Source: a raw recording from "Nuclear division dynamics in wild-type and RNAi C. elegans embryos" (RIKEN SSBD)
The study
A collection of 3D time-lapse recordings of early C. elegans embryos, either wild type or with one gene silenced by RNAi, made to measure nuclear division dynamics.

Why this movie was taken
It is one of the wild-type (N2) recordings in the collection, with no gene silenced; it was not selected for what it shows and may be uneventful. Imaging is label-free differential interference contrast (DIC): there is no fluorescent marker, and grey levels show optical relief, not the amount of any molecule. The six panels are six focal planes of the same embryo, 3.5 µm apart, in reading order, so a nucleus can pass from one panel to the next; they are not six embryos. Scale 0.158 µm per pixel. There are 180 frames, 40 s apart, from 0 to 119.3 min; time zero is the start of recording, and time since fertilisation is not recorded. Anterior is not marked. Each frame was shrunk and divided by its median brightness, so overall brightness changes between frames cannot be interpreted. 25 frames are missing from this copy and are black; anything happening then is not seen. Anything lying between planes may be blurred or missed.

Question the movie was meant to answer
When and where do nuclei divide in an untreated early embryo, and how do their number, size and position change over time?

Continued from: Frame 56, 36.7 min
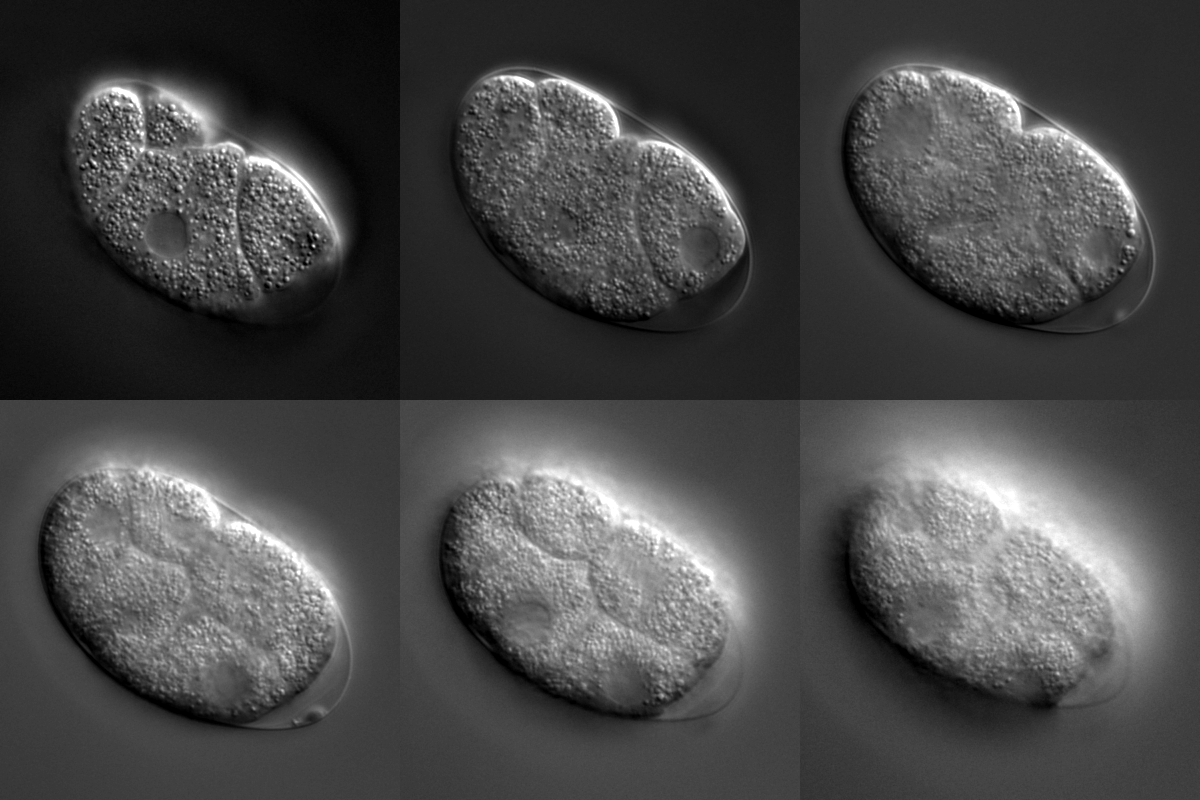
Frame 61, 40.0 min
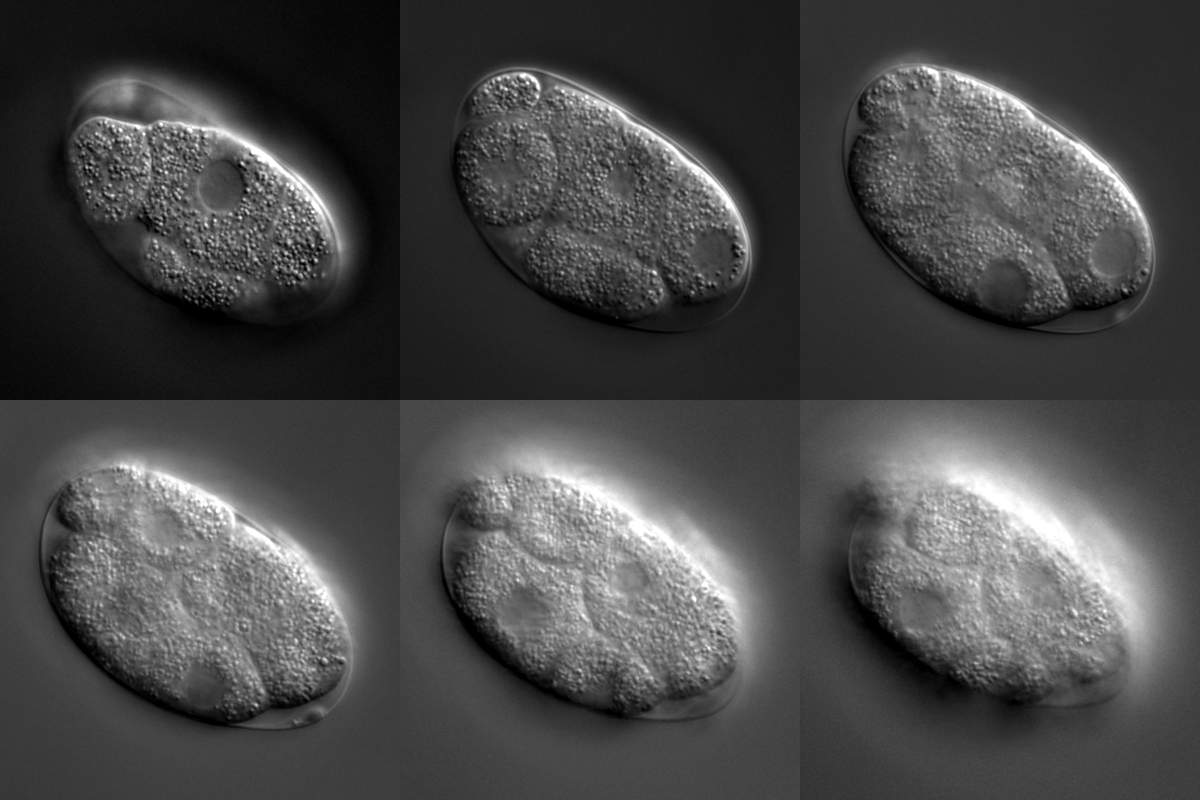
P2 has divided unequally, bringing the embryo to eight cells and completing this round, with P2 last, after EMS. P2's diffuse clearing was still elongated within one cell at 38.0 min. By 39.3 min a cleft separated a small cell at the posterior-ventral tip, next to E, from a larger, rounded dorsal sister. Their size and position identify them as P3, the germline precursor, and C. Elsewhere, PAR polarity drives this unequal division; the segregated fate determinants cannot be seen here.

E and MS now have small, re-forming nuclei, E's visible first, and the ventral notch has flattened as the cells relax after mitosis.

ABpl's nucleus moves more than one diameter anteroventrally in the uppermost plane, while ABar's rises one plane or more and E leaves that plane. Some rolling about the long axis would explain this, but ABpr's nucleus barely moves, so cells are probably also sliding past one another. ABpl's direction fits its known chiral movement. A posterior gap opens as the anterior gap narrows.

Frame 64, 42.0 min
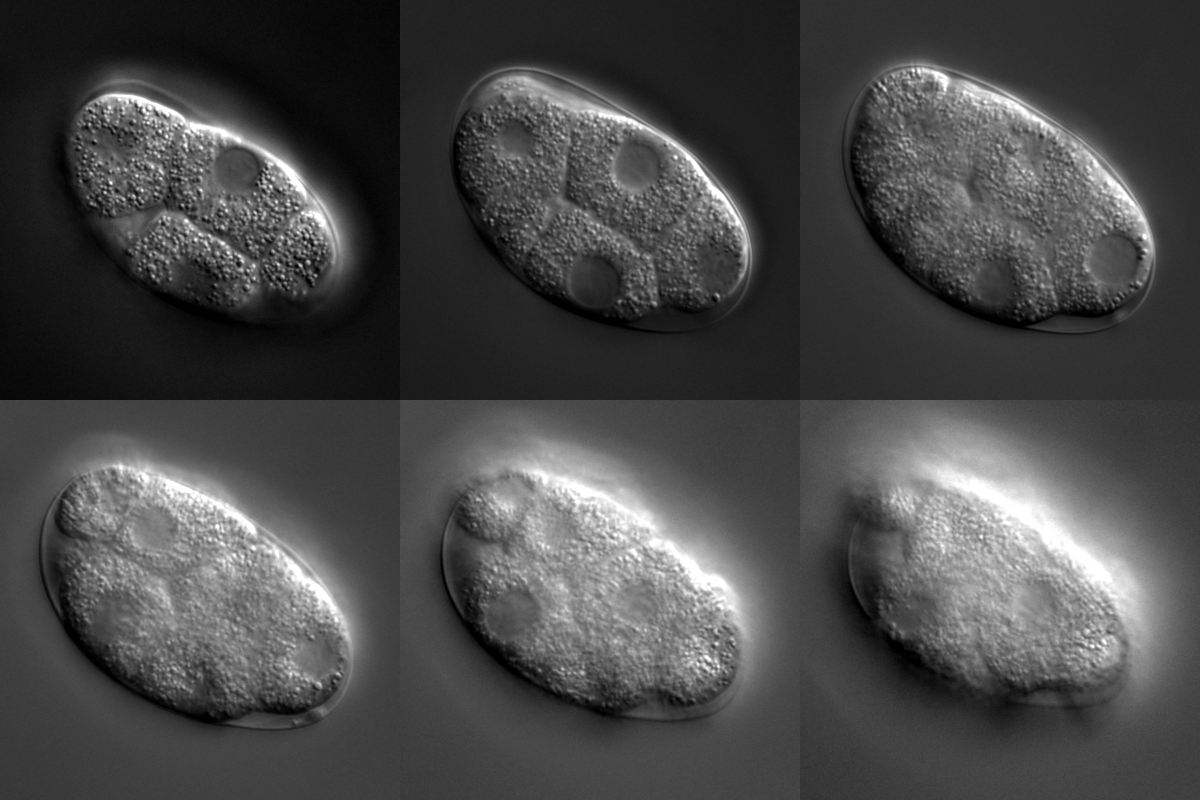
The eight-cell embryo is rolling about its long axis, mostly between 40.0 and 41.3 min, while C returns to interphase. Dorsal nuclei rise by about a plane (ABar's becomes sharp one plane shallower, and C comes up too), while P3 sinks from the upper planes to the deeper ones. ABpl's nucleus, on the left, turns ventrally and deeper; on the deep right side, MS's shifts dorsally and ABpr's becomes visible a plane higher. ABal's, at the anterior tip, moves little. These linked directions now favour a largely coherent roll over the cell sliding I emphasised at 40.0 min, though sliding may add to it. Cortical flow or relaxation after P2's division could drive it; DIC cannot tell.

C's diffuse centre becomes a round nucleus by 41.3 min, and the cell spreads against ABpl and fills the upper posterior gap, losing its mitotic rounding. P3's nucleus is still unclear. All four AB granddaughters keep bounded nuclei, so their next mitosis has not visibly begun.

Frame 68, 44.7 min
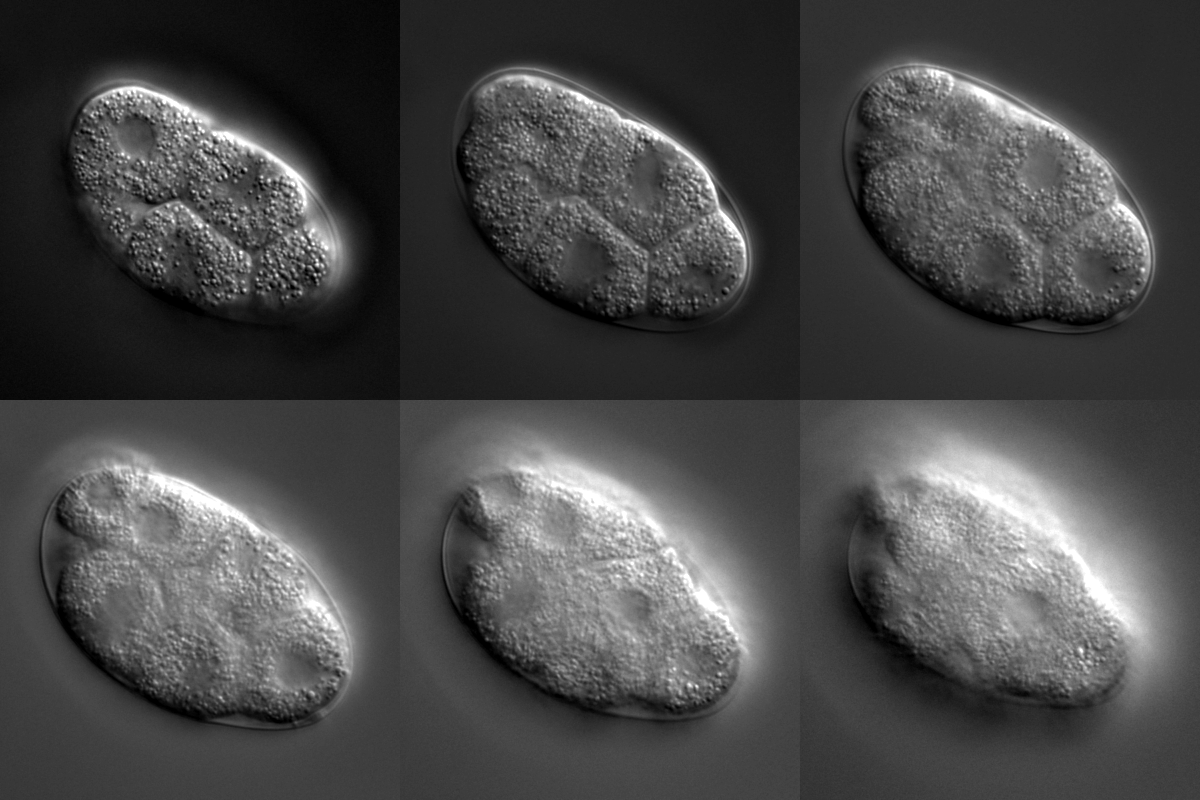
The AB granddaughters are entering their next mitosis together, ahead of the other lineages. At 42.0 min ABpl, ABar and ABal had large, smooth nuclei with sharp rims. Now each has a smaller or less distinct clearing with granules intruding at its edge, so their nuclear envelopes are probably breaking down or already have. ABpr, deeper and blurred, cannot be staged securely. No furrow cuts these cells, and chromosomes are not visible.

ABpl's clearing has moved off the ventral cortex toward the cell's middle, and ABar's has dropped about one plane. Astral microtubules probably centre the nuclei as centrosomes mature, as seemed to happen in AB earlier. The cells also round up: ABar and ABal now bulge apart at the shell with a cleft between them, probably reflecting rising cortical tension.

C's nucleus rises into the uppermost plane but stays round and bounded, implying interphase. Its movement opposes ABar's, so a simple continued roll does not explain both. E, MS and P3 show no clear division.

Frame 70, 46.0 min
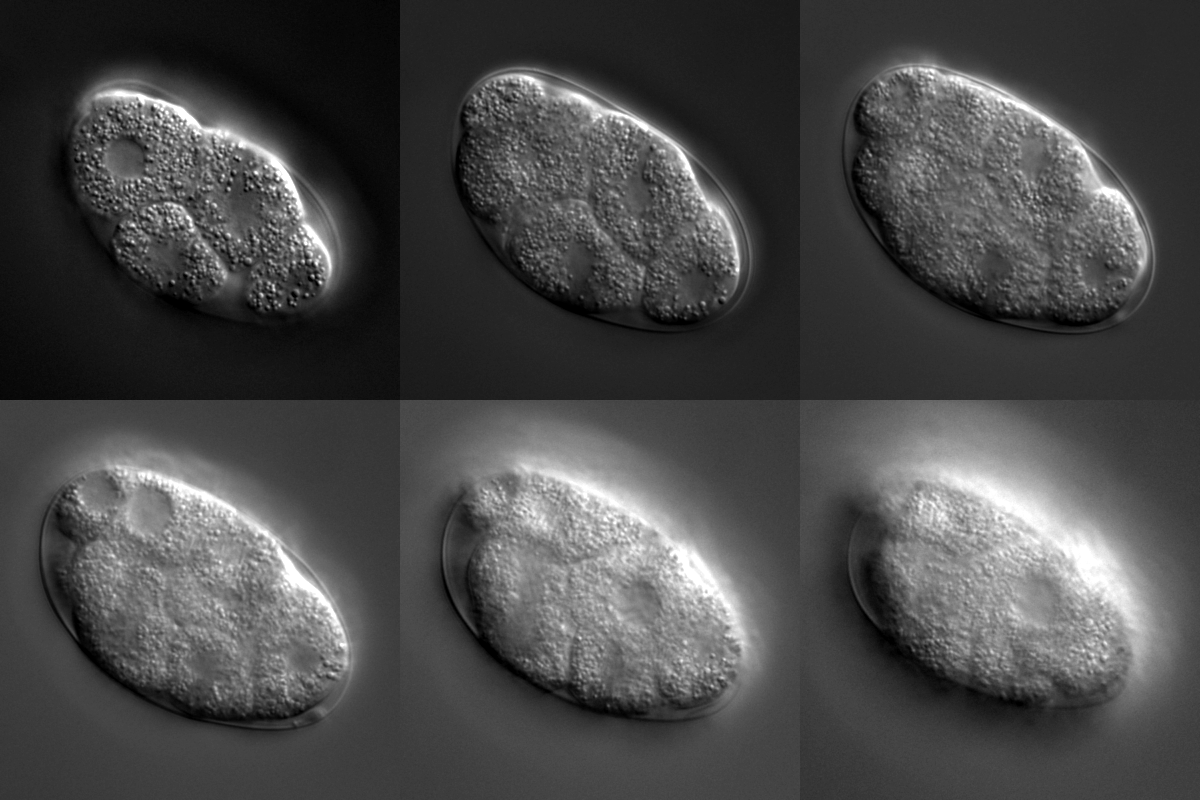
The AB granddaughters are now probably assembling or elongating their spindles, while C, E, P3 and MS remain in interphase. ABpl's former nucleus shrinks into an irregular, granule-crowded clearing in the middle planes, and new diffuse clearings appear in its shallower and deeper parts. These may be asters excluding yolk granules from a spindle lying partly along the viewing axis. ABar also gains a broad upper clearing above its narrowing central one. ABal's clearing is less distinct. ABpr, on the deep dorsal side, now shows only a broad, diffuse clearing where its nucleus lay, consistent with mitosis alongside its cousins. None has a clear furrow, so cytokinesis is not yet evident.

Rounding has spread to ABpl, which draws in its edges, leaving gaps beside ABal and beneath the ventral shell. Mitotic cortical tension is the likely cause.

C's nucleus is now sharply bounded, as are those of P3 and probably E, which come into focus side by side at the posterior end. MS keeps its round nucleus in the deepest planes, farther toward the anterior and ventral side than ABpr. Together they support the lag behind AB.

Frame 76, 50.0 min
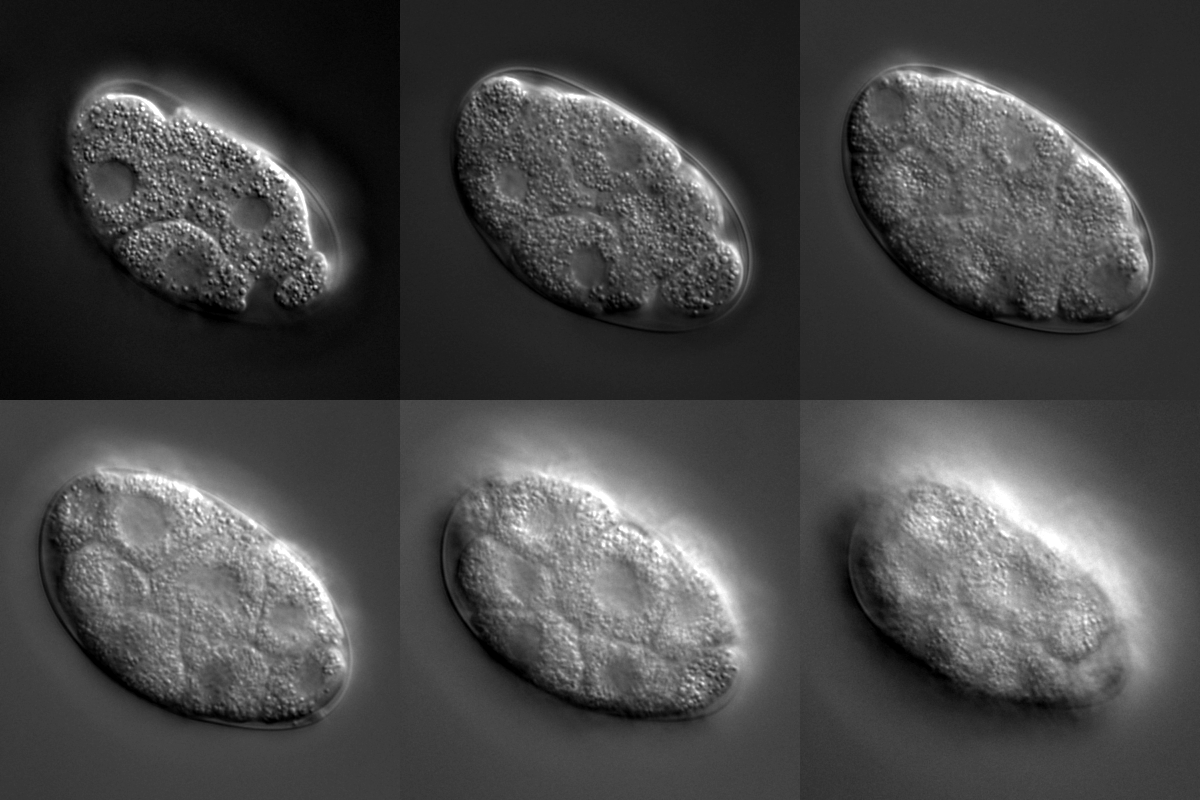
The AB granddaughters have completed their mitoses nearly together, bringing the embryo to about twelve cells while the other lineages lag. From 46.7 to 48.0 min, ABar and ABal split into rounded masses separated by clefts, and new borders also separate a shallower from a deeper daughter in ABpl. A deep neighbouring cell, probably ABpr, divides over the same minutes. These paired positions across depth confirm that the 46.0 min clearings belonged to separating spindles.

By 49.3-50.0 min, small smooth nuclei have sharp edges in the shallower daughters of ABar and ABpl, as chromosomes decondense and envelopes rebuild; deeper ones are less certain. The daughters flatten together as mitotic tension probably falls, although the anterior-tip cell still stands apart.

C, E and P3 keep bounded nuclei, with P3's at the posterior tip and E's larger one beside it on the ventral side. MS's large deep nucleus also stays intact and becomes plainer one plane higher. These intact envelopes fit the slower cycles of the C, P and mesendoderm lineages.

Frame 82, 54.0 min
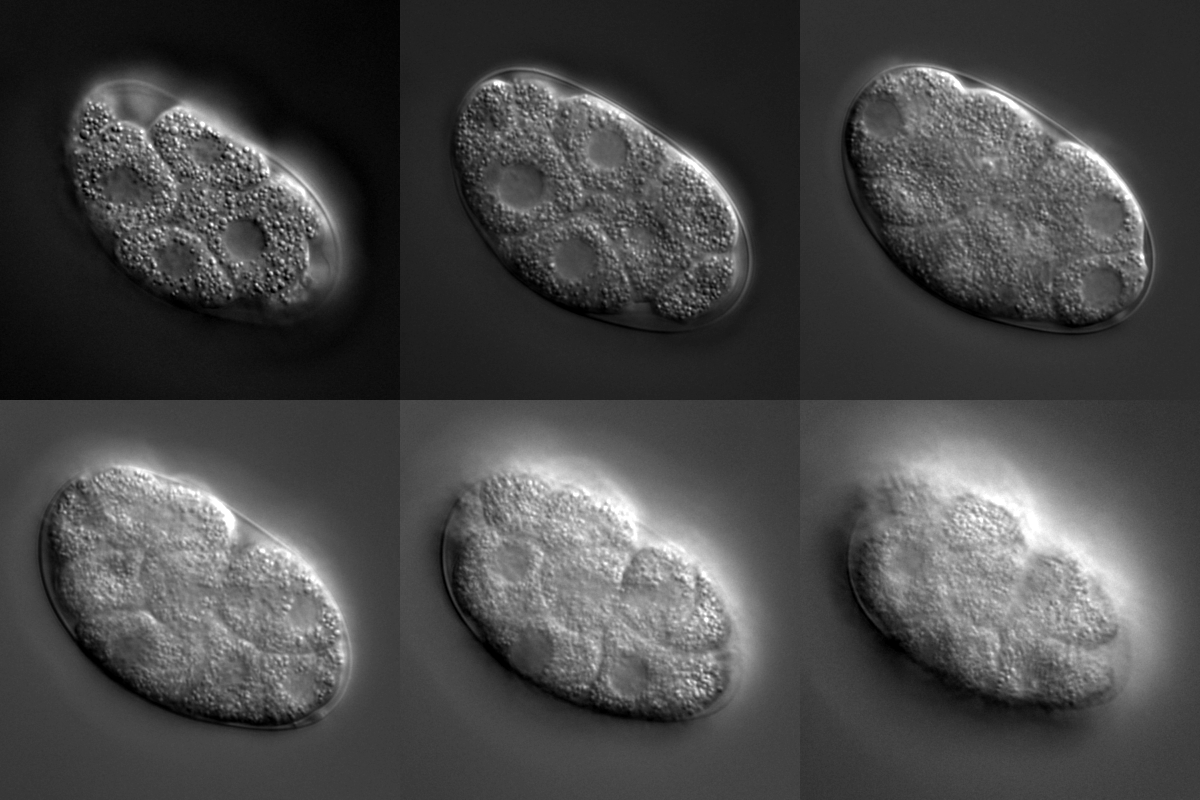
MS and E have entered mitosis, and MS is already cleaving, while the AB daughters return to interphase. MS's deep nucleus loses its edge by about 51.3 min and E's, beside P3, by about 52.7 min. Both become broad clearings that lengthen by 53.3 min, as expected when envelopes break down and spindles assemble and elongate. The ventral cleft between the two cells deepens as they bulge apart, consistent with mitotic rounding. At 54.0 min a border cuts across MS between its future daughters, and E's ventral outline begins to notch, so MS leads its sister slightly. P3's nucleus at the posterior tip remains bounded, as expected for the slower germline precursor.

The shallow AB nuclei enlarge and sharpen, as expected from nuclear import and probable S phase. Their cells also rearrange: one of ABpl's daughters spreads toward the anterior shell as the small ABal daughter at the anterior tip leaves the uppermost plane, and posterior cells draw back from the shell. Nuclei shift in differing directions, favouring cell sliding over a simple roll. C and P3 remain in interphase, consistent with their slower cycles.

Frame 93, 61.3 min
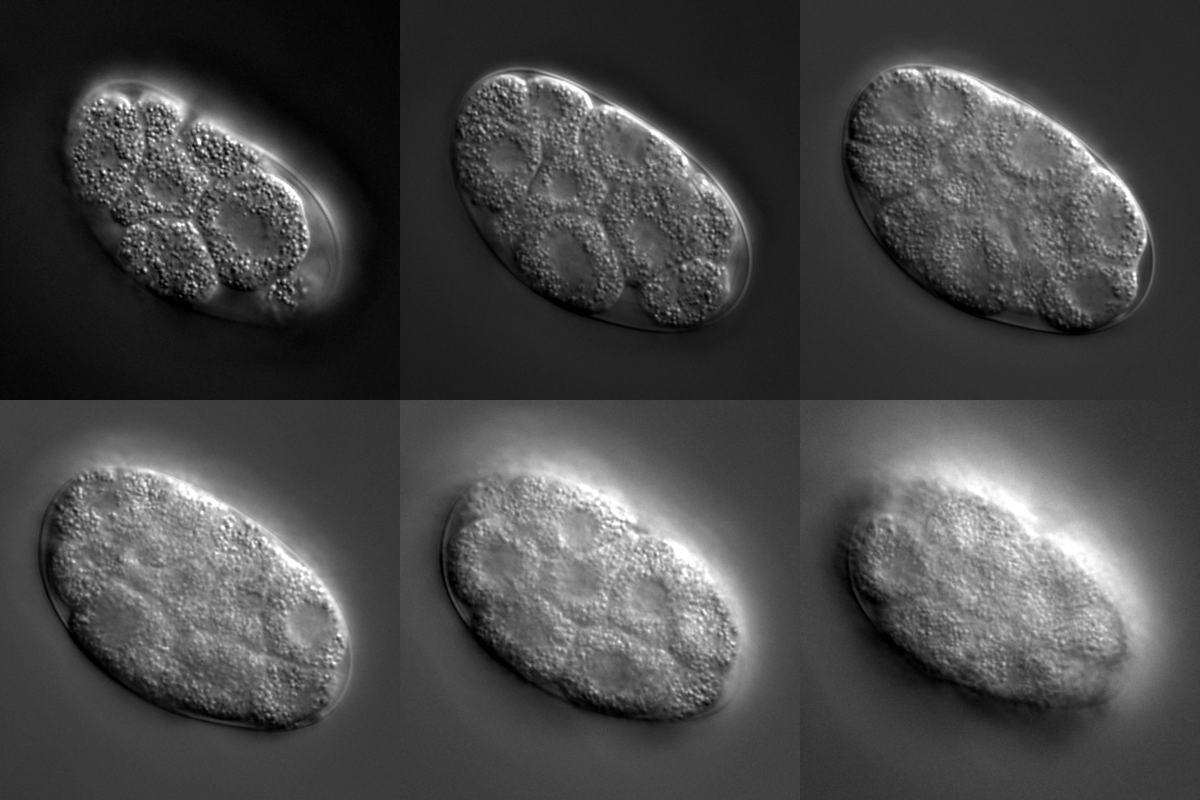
MS and E have finished dividing, C has divided and several AB cells are now approaching their next mitosis. E's furrow cuts in from the ventral surface at 54.7 min, by when borders also separate MSa from MSp. From about 56 min the irregular mitotic clearings give way to small round nuclei on both sides of each new border, and the ventral cleft closes as the cells relax. Ep's nucleus re-forms beside P3's at the posterior tip, Ea's lies deeper and more anterior.

A large upper cell, best identified as C by its mitosis about 18 min after birth, loses its round nucleus. Its clearing elongates by 57.3 min, a border splits it by 58.7 min, and both daughters show re-forming nuclei by 61.3 min. That implies about 15 cells, though overlap prevents an exact count.

Towards the anterior, the shallow AB nuclei stay large and sharp to about 60 min. By 61.3 min their edges blur and the cells round up, drawing away from the shell, so envelope breakdown is probably starting. This near-synchrony fits a shared AB clock. P3's large nucleus stays bounded, making it the last of the eight founder-stage cells to divide.

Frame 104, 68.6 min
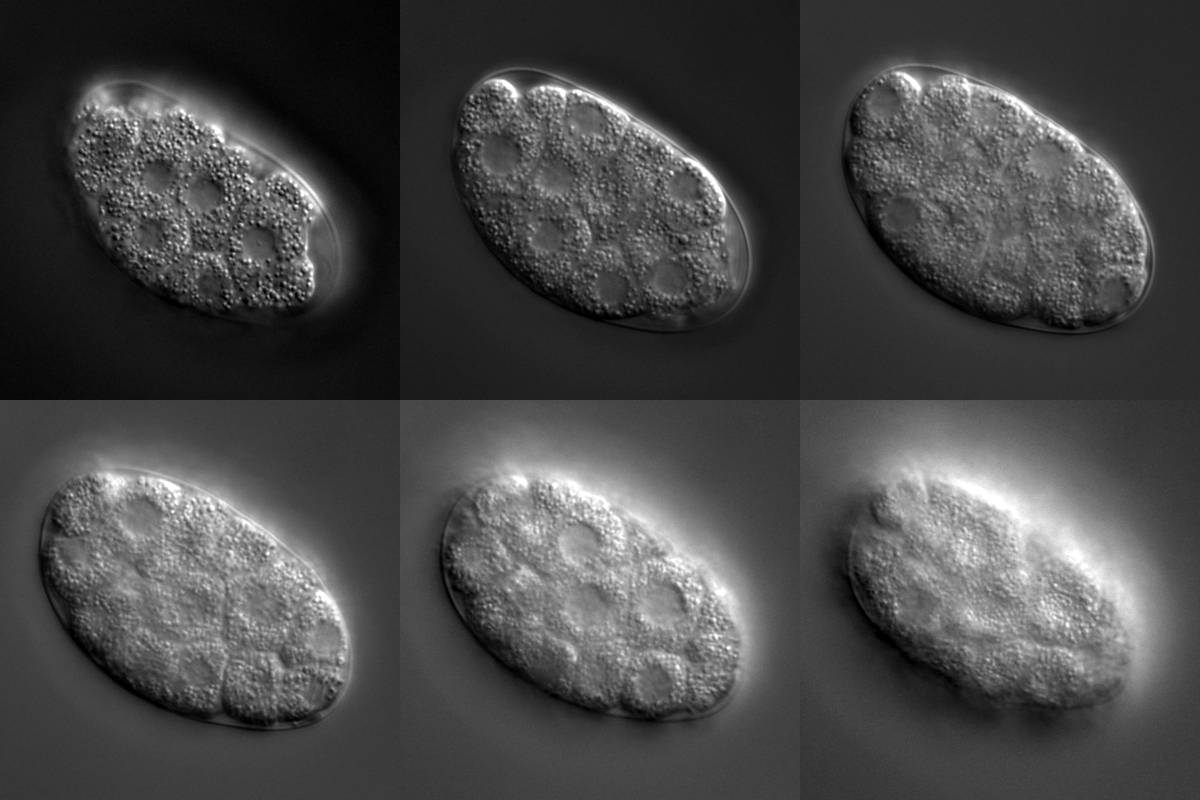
The AB lineage has completed another nearly synchronous round of mitosis and returned to interphase. The upper AB cells still hold large, blurred mitotic clearings at 62.0 min but are cut by furrows at 63.3 min, and by 64.0 min they are smaller and separated by new borders and clefts. Faint clearings at 65.3 min become small, bounded nuclei by 67.3-68.6 min, as expected if envelopes rebuild and import resumes. If all eight AB cells divided, the embryo has about 24 cells once P3's probable division is counted, but overlap prevents a full count.

P3 also appears to divide at the posterior tip. Its large nucleus fades at 61-62 min and is gone by 63.3 min, and by 64.0 min a small clearing lies in a middle plane with another about 7 µm deeper. The middle-plane one becomes a bounded nucleus. These are probably D and P4, though which is which cannot be told.

Several deep central nuclei, the MS and E daughters, stay round and enlarge to sharp outlines throughout, supporting their slower cycles.

AB cells are now smaller because early divisions partition existing cytoplasm without growth. Their clefts shallow as mitotic tension probably falls.

